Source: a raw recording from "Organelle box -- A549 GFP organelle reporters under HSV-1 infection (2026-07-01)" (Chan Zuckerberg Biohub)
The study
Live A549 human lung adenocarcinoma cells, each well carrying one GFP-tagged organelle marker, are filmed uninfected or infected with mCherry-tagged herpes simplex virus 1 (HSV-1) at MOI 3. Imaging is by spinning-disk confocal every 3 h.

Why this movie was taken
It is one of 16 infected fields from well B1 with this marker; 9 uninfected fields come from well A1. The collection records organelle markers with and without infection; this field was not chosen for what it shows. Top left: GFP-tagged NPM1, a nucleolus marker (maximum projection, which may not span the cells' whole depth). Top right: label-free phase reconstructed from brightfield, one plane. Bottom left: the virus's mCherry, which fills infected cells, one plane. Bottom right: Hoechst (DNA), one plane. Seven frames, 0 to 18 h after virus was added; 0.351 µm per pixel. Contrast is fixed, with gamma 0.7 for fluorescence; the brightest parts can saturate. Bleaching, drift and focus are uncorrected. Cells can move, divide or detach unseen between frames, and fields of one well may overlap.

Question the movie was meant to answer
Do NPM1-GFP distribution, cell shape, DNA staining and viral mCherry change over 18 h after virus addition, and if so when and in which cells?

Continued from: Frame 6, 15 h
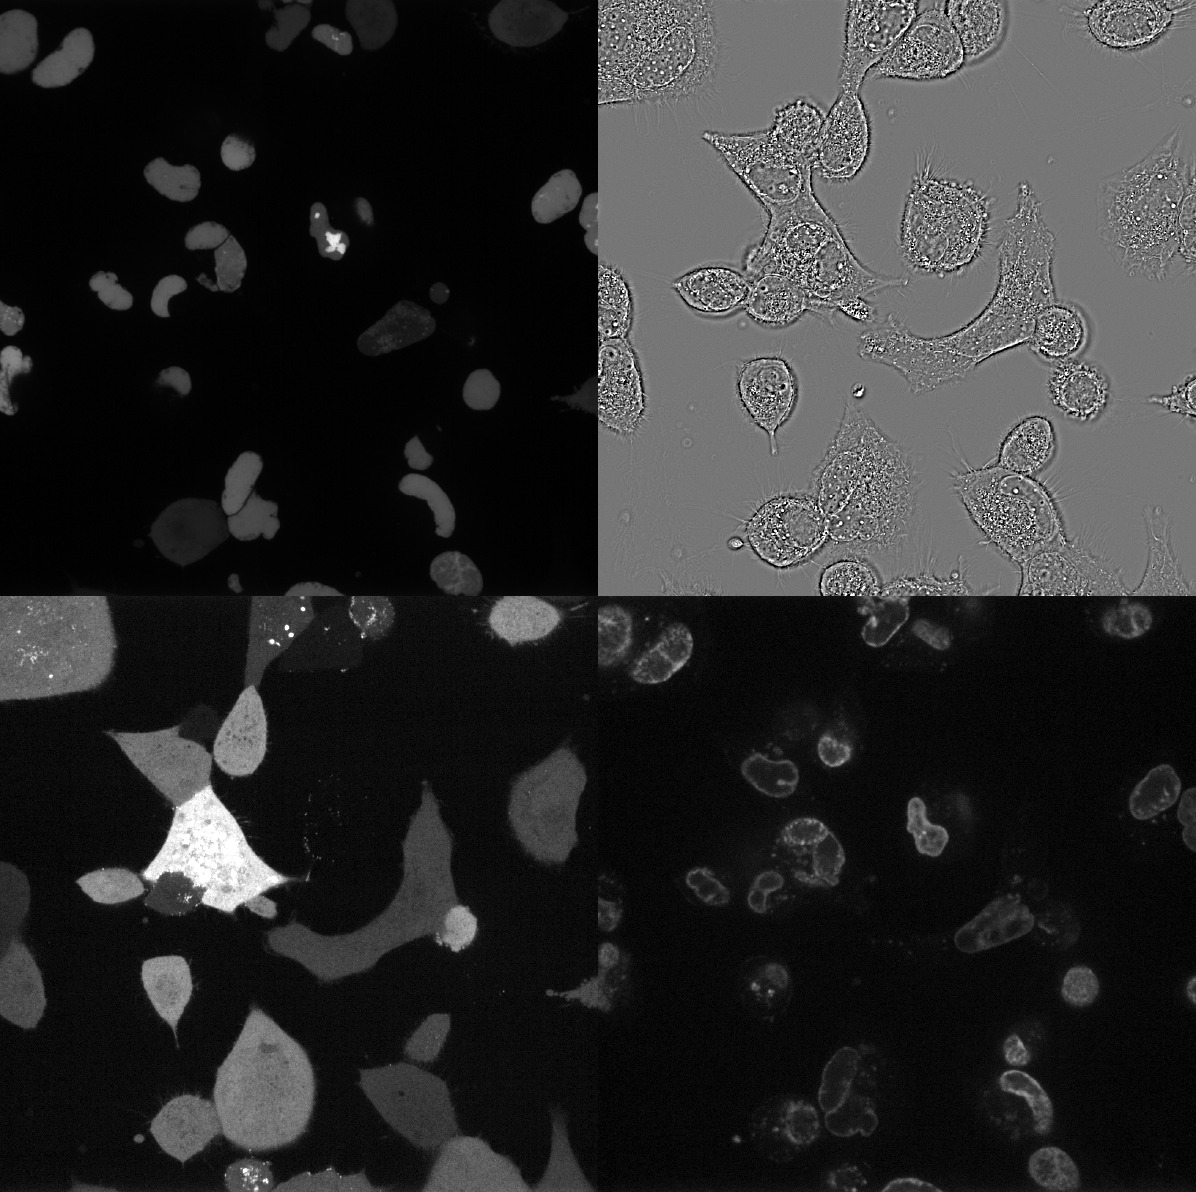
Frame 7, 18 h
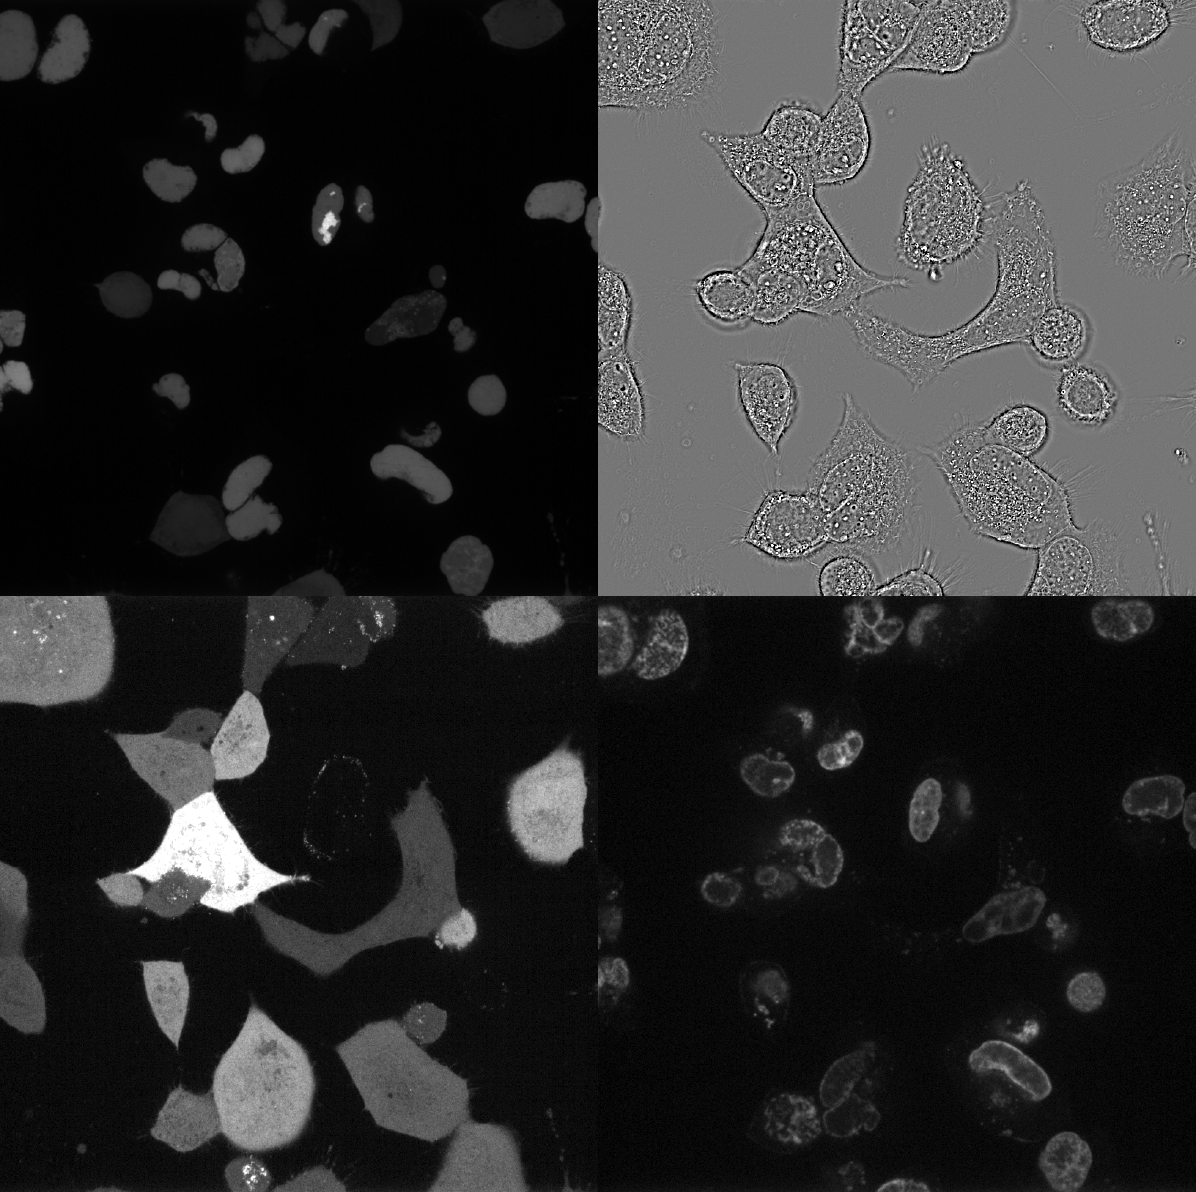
The infection is diverging into late nuclear breakdown and continued resistance. Nuclear retention has failed in two more positive cells: the small cell beside the brightest positive has rounded, and NPM1-GFP now fills its body around a Hoechst-rimmed nucleus, while a cell at the field edge has pulled back onto retraction fibres as NPM1 filled its cytoplasm. Escape therefore coincides with contraction in these cells. Three of the four cells leaking at 15 h still do so; the fourth has withdrawn from the field, leaving thin GFP-bearing strands. In the leaking cell beside the broad spread cell, Hoechst has gone from a loose ring to scattered speckles, consistent with further chromatin disruption. A large bright cell in the field corner also has a speckled nucleus but its NPM1 stays nuclear, so these changes need not coincide.

Late starters are still building viral protein: the two cells that brightened at 15 h are stronger again, and their rimmed nuclei have enlarged to about 330 µm² in outline from 210–240 µm², consistent with expanding replication compartments or with nuclear flattening.

The apparently binucleate holdout still lacks diffuse mCherry and has re-elongated. Both nuclei now show dense NPM1 foci, so the second one's dimness at 15 h was probably focal. Puncta outline it more densely, and a few now ring the isolated blebbed cell too, favouring surface-bound material shed by other cells. The blebbed cell is otherwise negative with uniform NPM1, but it began with only weak nucleolar contrast, so it is poor evidence that dispersal occurs without infection.

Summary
NPM1 normally concentrates in nucleoli, where it supports ribosome assembly. In other work, HSV-1 replication compartments displace chromatin (PMC6832731) and the virus redistributes NPM1, partly through UL24 (PMC3019417). At 0 h, many cells had dense, branching NPM1 nucleoli, some already had weak contrast, and none expressed detectable mCherry. By 3 h, nucleoli had thinned or fragmented in most cells and several cells had rounded, before clear reporter expression. Several cells were mCherry-positive at 6 h; mCherry lay over about half of the nuclei by 9 h and nearly nine in ten by 18 h, with cells starting at different times. From 9 h, Hoechst formed rims in many nuclei, consistent with growing replication compartments, while NPM1 became nearly uniform. Nuclei with clear nucleolar contrast fell from about three-quarters to under one-tenth. Cells rounded and lost contact with neighbours, but some later re-spread. At 15–18 h, NPM1 also filled the cytoplasm of six positive cells, suggesting failed nuclear retention, and chromatin became speckled in some nuclei. One apparently binucleate, mCherry-negative cell kept dense nucleoli to the end.

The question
Largely answered. All four features change. NPM1 thinning and rounding appear by 3 h, in most and several cells respectively; clear mCherry appears in some cells at 6 h; rimmed Hoechst appears at 9 h. Two further infected fields lost nucleolar NPM1 on a similar course. Three uninfected fields did not: about 80–95% of their nuclei kept nucleolar contrast at 18 h, and their cells stayed mostly spread and gained nuclei. Imaging, Hoechst or bleaching therefore cannot account for the loss, and exposure to virus is the likely cause. The controls come from one other well and the fields are not independent replicates, so a well or inoculum effect is not excluded. mCherry is a late and imperfect guide to which cells are affected: one spread cell cleared chromatin and began losing nucleolar NPM1 while mCherry was barely above background. A blebbed negative cell has uniform NPM1, but it started with weak contrast. Three-hour gaps limit ordering and cell tracking.

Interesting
1. NPM1 spreads into the cytoplasm in six positive cells, yet remains nuclear in the brightest mCherry cell and in one with speckled chromatin. Several leaking cells contracted in the same interval. Nuclear retention may therefore fail independently of reporter load or chromatin disruption, perhaps with the contraction of a dying cell. The leakage is clear, its cause unknown. Test it with an inert nuclear-localised reporter, lamin staining and export or caspase inhibitors.

2. The apparently binucleate cell, which could be two overlapping cells, keeps dense nucleoli and no diffuse mCherry, while mCherry puncta trace its outline. Puncta also ring the negative blebbed cell at 18 h, so they probably reflect shed material landing on cell surfaces. The holdout may have escaped infection, or blocked it after attachment. The persistence is clear, the reason speculative. Test it by staining for ICP4, capsids and interferon-induced proteins, and by z-stacks to place the puncta.

3. Nuclear remodelling can precede the reporter: nucleolar NPM1 falls in most cells by 3 h, and chromatin cleared in a late-starting spread cell at 12 h, before its mCherry rose strongly by 15–18 h. Confidence is good for the order and low for the mechanism. Test it with faster imaging and an immediate-early viral marker in the same cells.

4. The brightest cell partly rounded by 9 h but re-spread by 12 h while mCherry rose, so rounding can be reversible despite heavy viral expression. Confidence is moderate, given the sparse sampling. Test it with faster imaging of actin and focal adhesions alongside uninfected controls.

